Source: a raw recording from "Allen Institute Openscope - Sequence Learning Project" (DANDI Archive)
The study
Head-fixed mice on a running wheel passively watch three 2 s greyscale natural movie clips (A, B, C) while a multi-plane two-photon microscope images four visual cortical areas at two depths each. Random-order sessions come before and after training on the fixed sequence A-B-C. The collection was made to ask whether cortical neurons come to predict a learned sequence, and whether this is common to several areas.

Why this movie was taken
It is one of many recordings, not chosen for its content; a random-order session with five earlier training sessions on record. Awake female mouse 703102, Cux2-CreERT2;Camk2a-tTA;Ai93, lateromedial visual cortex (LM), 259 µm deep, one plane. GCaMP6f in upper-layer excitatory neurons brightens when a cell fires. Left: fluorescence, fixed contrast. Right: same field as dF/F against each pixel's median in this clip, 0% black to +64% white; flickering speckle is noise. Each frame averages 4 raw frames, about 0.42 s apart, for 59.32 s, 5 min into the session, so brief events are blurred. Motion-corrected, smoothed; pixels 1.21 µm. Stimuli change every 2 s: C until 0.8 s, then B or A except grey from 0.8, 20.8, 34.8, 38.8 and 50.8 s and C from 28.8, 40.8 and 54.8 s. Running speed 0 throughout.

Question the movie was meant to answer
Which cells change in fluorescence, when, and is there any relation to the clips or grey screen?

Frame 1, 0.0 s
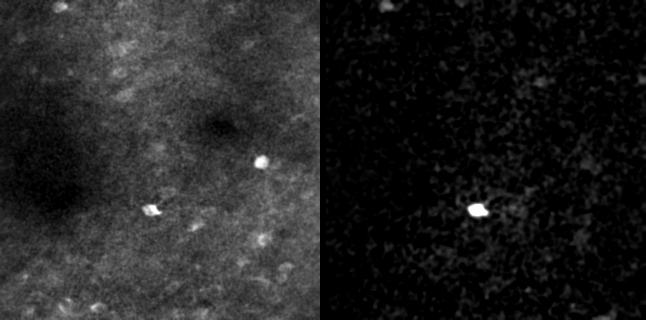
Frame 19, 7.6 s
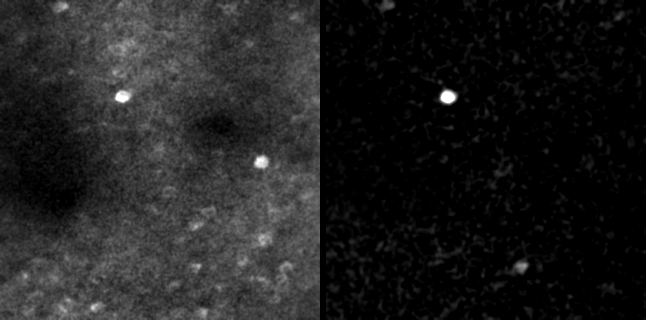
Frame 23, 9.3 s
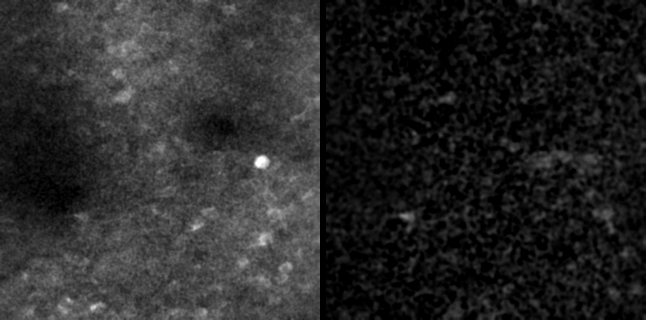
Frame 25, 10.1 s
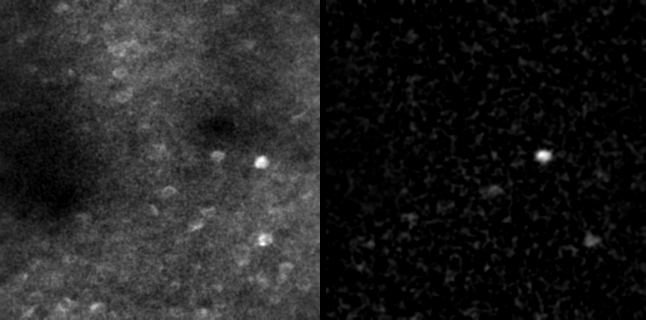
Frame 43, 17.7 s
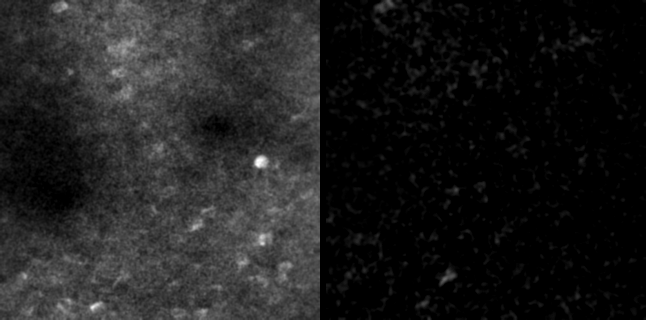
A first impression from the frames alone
Faint tissue-wide calcium signal follows clip B onsets more reliably than A onsets, while strong somata stay sparse. The frames show diffuse dF/F episodes without matching strong somatic recruitment (9.3, 15.1-16.0, 25.2, 37.4, 43.3-43.8, 59.3 s). The earlier measurement found a rise of about 3% on average, 0.3-0.9 s after 11 of 12 B onsets, after all three C onsets (weaker), and after only half of ten A onsets. It is known that neuropil pools axons and dendrites, so it can carry shared visual drive that is invisible in a few sparse somata. It is inference that B drives LM input or dendrites here. B may simply contain stronger motion or contrast; a learned A-to-B effect is possible but untested. The B response was not clear in a recording of the same field a day later, and a few episodes include focus change.

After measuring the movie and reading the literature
Clip B "tissue glow" is probably stray light
After movie clip B the whole image does brighten faintly, but at 12 of 12 onsets dark blood-vessel shadows gained more than a calcium signal scaled to tissue brightness predicts, and on average as much as bright tissue, so most of the glow is probably stray light (perhaps from the stimulus screen) and not brain activity.

Untested first: the cause. I had no clip luminance, no dark frames and no record of shielding, so "screen light" is an inference.

Neuropil, the mesh of axons and dendrites between cell bodies, can respond to vision more reliably than single cells (PMC5519560). The first reader proposed this for a faint glow after clip B. The glow exists: raw neuropil rises 2.8% after B (11 of 12 onsets) and 0.2% after A (6 of 10), and lateral motion does not explain it.

A calcium signal should be larger where there is more labelled tissue. This one is not. The darkest tenth of the field gains 56 counts and bright tissue 58, where brightness scaling predicts about a third as much in the dark; the dark excess is 35±3 counts and positive at 12 of 12 B onsets, against 4 of 10 A onsets. Sixteen tiles gain 44-72 counts regardless of brightness. Split into flat pedestal and tissue-scaled gain, B is +55±7 counts (12 of 12) and +0.25±0.81% (5 of 12); an injected 3% gain is recovered. Display inversion and time window do not change this.

In the five other movies the B rise is in two. A different mouse imaged in AM shows the same pedestal (3 of 3 B onsets), and its clip profile predicts the one here (r=0.60). The pre-training session of this mouse shows pedestal (5 of 5) plus a possible true gain response (4 of 5). The same field next day shows no clear pedestal, from only 5 B onsets.

Some measurements do not fit. The C rise is not in the pedestal (1 of 3). The pedestal drifts during grey in this movie (19±14 counts), where a steady screen should be flat, though it is flat in the AM movie (3±4). The two fitted terms trade errors. Gain profiles transfer weakly between some mice. These leave room for out-of-focus calcium fluorescence (about 12%) and for a small true B response below about 2%.

Stray light is about 80% likely for the B pedestal in this excerpt. I make no claim for the rest of the session or dataset. Learning is not needed: the B rise was larger before training, although running differed. Active cell counts follow gain (r=0.48) and not pedestal (r=-0.01). Stimulus-light crosstalk is a known problem (PMC9041195), so nothing biological is new. Correlating the pedestal with each clip's mean luminance over the full session, or with co-recorded planes, would decide it.

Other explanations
1. Tissue-scaled neuropil calcium response to B (first reader) as the main cause: about 5%. Against: 12/12 dark excess, gain +0.25±0.81%. A gain response up to about 1.8% (mean + 2 SEM) is not excluded, and rec_16015692 may have one (4/5).
2. Out-of-focus fluorescence from calcium activity above the plane, falling evenly over the field: about 12%. For: it would be clip-locked, could ramp in grey, and could be shared across mice that see the same clip. Against: vessels should shade it; the same field next day shows none (2/5); the profile matches another mouse and area. Untested: other depths.
3. Learned A-to-B prediction: under 1%. The B rise was larger before training (5/5, +6.4%), though that session was with running. Here it also follows C (+2.7, +7.6) and grey (+0.4, +0.5, +2.5).
4. Lateral or depth motion: about 1%. Shift regression leaves it; depth was not measured.
5. Haemodynamics or arousal: about 1%. Expected to act as gain (inference); pupil not available, running 0.

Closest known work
Nearest: PMC9041195 (opened, passages): crosstalk between stimulation light and fluorescence detection in two-photon imaging is a known problem, and spectral separation is not always enough. Same: stimulus light as suspected contaminant. Differs: a hardware paper, not this dataset. Left as new: only that these excerpts appear to carry such a pedestal; no new biology.
PMC5519560 (opened, passages): neuropil responses to gratings in mouse V1 L2/3 are more reliable than somatic ones. Same: the first reader's proposal. Differs: V1, gratings; here the B rise does not scale with tissue.
PMC10192216 (opened, passages): another OpenScope two-photon dataset; passages read do not discuss stray light.
PMC7515906 (not opened, abstract opening): Drosophila set-up with bandpass filters for simultaneous stimulation.

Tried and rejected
Row-banding test: nothing in 6 of 6 movies, uninformative after 4-frame averaging and smoothing. Shift and similarity: rejected as cause. Preceding-clip effect: 2-5 cases per pair, no effect limited to A>B. Pedestal/gain split in movies without the B rise: no B-A difference (p 0.14-0.71), so the method does not create one. My earlier statement that the gain profile does not transfer between mice was too strong and is withdrawn. Literature on display light in mouse cortex imaging: little found. The last line of a check, a bootstrap interval, failed; I use the SEM from a check.
Could processing make it? Averaging four frames blurs timing but cannot make a flat clip-locked pedestal; 0.9 px smoothing cannot carry tissue signal into a wide vessel shadow; three display inversions agree. Right-panel dF/F was not used for the result. Excerpting is a real limit: one minute of a session of 39,977 raw frames.

